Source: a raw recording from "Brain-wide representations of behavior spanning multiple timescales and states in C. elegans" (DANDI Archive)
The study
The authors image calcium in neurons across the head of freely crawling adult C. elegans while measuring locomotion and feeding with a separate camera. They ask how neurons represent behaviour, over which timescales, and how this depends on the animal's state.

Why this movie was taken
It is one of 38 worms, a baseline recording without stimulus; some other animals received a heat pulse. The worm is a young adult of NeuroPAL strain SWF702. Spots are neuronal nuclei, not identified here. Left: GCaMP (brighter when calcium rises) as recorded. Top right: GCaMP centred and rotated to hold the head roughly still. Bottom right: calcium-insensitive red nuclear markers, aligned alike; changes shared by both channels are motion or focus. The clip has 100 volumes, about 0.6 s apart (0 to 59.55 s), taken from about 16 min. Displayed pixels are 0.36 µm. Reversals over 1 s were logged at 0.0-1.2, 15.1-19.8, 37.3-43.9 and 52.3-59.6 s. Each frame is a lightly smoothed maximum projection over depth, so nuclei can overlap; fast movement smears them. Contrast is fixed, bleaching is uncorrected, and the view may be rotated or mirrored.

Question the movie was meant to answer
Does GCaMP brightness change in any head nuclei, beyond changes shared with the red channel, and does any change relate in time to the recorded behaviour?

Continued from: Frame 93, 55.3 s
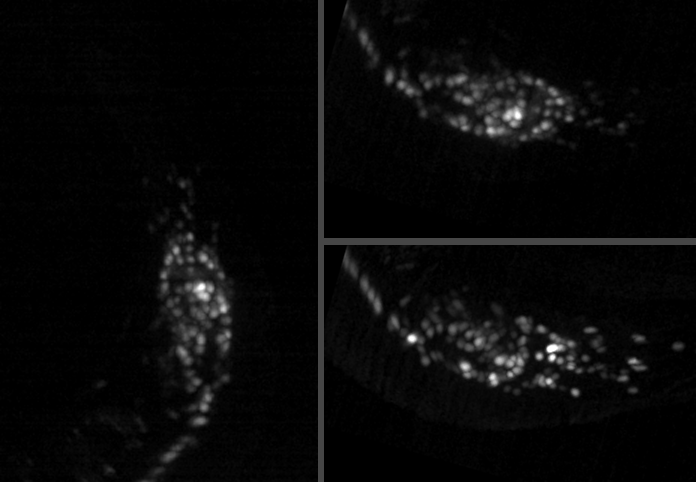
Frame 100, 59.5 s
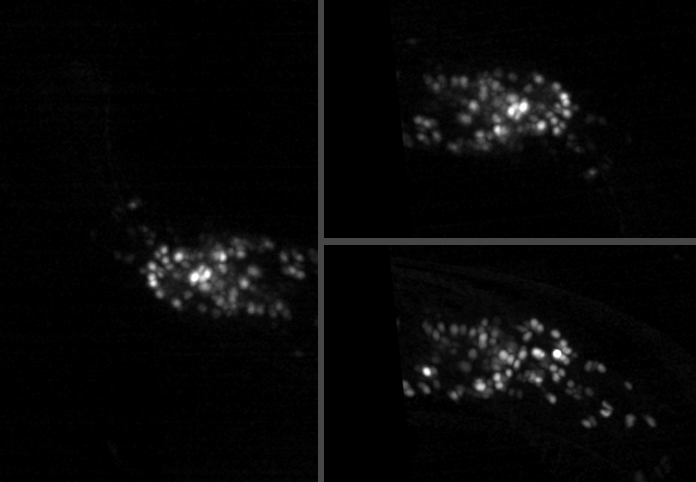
The worm keeps backing to the end of the clip, and its neck changes from a dorsal to a ventral bend. Cord nuclei still line the convex side at 55.9 s, the neck is nearly straight in the streaked 56.5 s volume, and by 57.7 s the cord lies on the concave side. Ventral muscle probably contracts as dorsal muscle relaxes. The head then rotates dorsally by over 90° by 59.5 s while staying ventrally curved, as expected when a worm backs along a ventrally curved path.

The mid-ganglion pair completes its rise, reaching over 40% above its level at reversal onset by 56.5 s and holding near there. The dorsal-edge anterior nucleus stays low whichever way the neck bends, supporting suppression by backing. Nuclei at the front of the dorsal edge do brighten by 57.7-59.5 s, so this does not extend to all its neighbours.

The posterior nucleus rises at 57.1-58.3 s with its red counterpart at its usual level; its drop by 59.5 s is shared by the red channel and may be focus. The ventral-edge nucleus also brightens with the ventral bend, while backing continues, so it is not confined to turns after a reversal.

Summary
The worm's head ganglia feed motor neurons that contract dorsal and ventral muscle. Depolarisation generally lets calcium in, which nuclear GCaMP reports with a lag. In other work, AVA-type neurons favour backing, while AVB, RIB and RME-type neurons are more active in forward crawling (PMC11326294, PMC13661047).

As a logged reversal ended at 1.2 s, the worm entered a sustained ventral, omega-like coil, which opened from about 9 to 13 s. It backed again at 15.1-19.8 s, its head drawn round a tight ventral arc, and left through a dorsal bend. Head and neck then bent alternately, as in forward crawling, until the 37.3-43.9 s reversal. A brief ventral bend followed, turning dorsal by 46.9 s. The final reversal began at 52.3 s and carried the neck from dorsal to ventral curvature.

A mid-ganglion pair rose when backing began, and a dorsal-edge anterior nucleus fell in backing and recovered afterwards. Their red signals changed far less.

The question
Yes, in this one worm. The clearest case is a dorsal-edge anterior nucleus. It rose from 5 to 8 s, fell through the 15.1 s reversal, climbed from 20.5 to 24 s, declined from 31 s and further in the 37.3 s reversal, partly recovered by 51 s, then lost half its brightness after 52.3 s. Its red counterpart stayed roughly level (the 11-13 s dimming was shared). With a 2 s lag allowed, its level ran opposite to the logged reversals (r = -0.77), and shifting the reversal record in time never matched this.

The mid-ganglion pair rose about 10% at the 15.1 and 37.3 s onsets, dropped about 15% as the third reversal ended, and rose over 40% after 52.3 s, with no matching red rise. It sat near the display limit for most of the first 27 s, which hides change there, and it declined slowly over 24-37 s. Its link to backing is likely but less exact. Smeared volumes such as 6.6 and 13.8 s are unreadable; overlap in the projection and one-minute sampling limit all of this.

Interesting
1. The pair and the dorsal-edge nucleus move oppositely at reversal onsets, resembling the known AVA and RME opposition (PMC13661047). RMED's cell body is dorsal (PMC4854516), which fits the second nucleus. Confidence: moderate for the activity, low for identity. Test: identify both by NeuroPAL and fit red-corrected traces to velocity and curvature over 16 minutes.

2. A nucleus posterior to the pair rose in the second and fourth reversals and faded over seconds after the first and second, but barely rose in the third, when the neck was mostly dorsally bent. It stayed high as the second reversal ended in a dorsal bend, so pose alone is a poor explanation. It may need backing plus a ventral bend to start. Confidence: low to moderate. Test: compare ventrally and dorsally bent reversals.

3. A ventral-edge nucleus was bright through the first ventral coil, weak around the dorsal exit from the second reversal, and rose from 40 s ahead of the ventral exit from the third. RIV behaves this way in other work (PMC11326294), but this nucleus also brightened during the last reversal's ventral bend, and its red counterpart is crowded. Confidence: low to moderate. Test: identify it and ask whether its late-reversal level predicts turn direction.

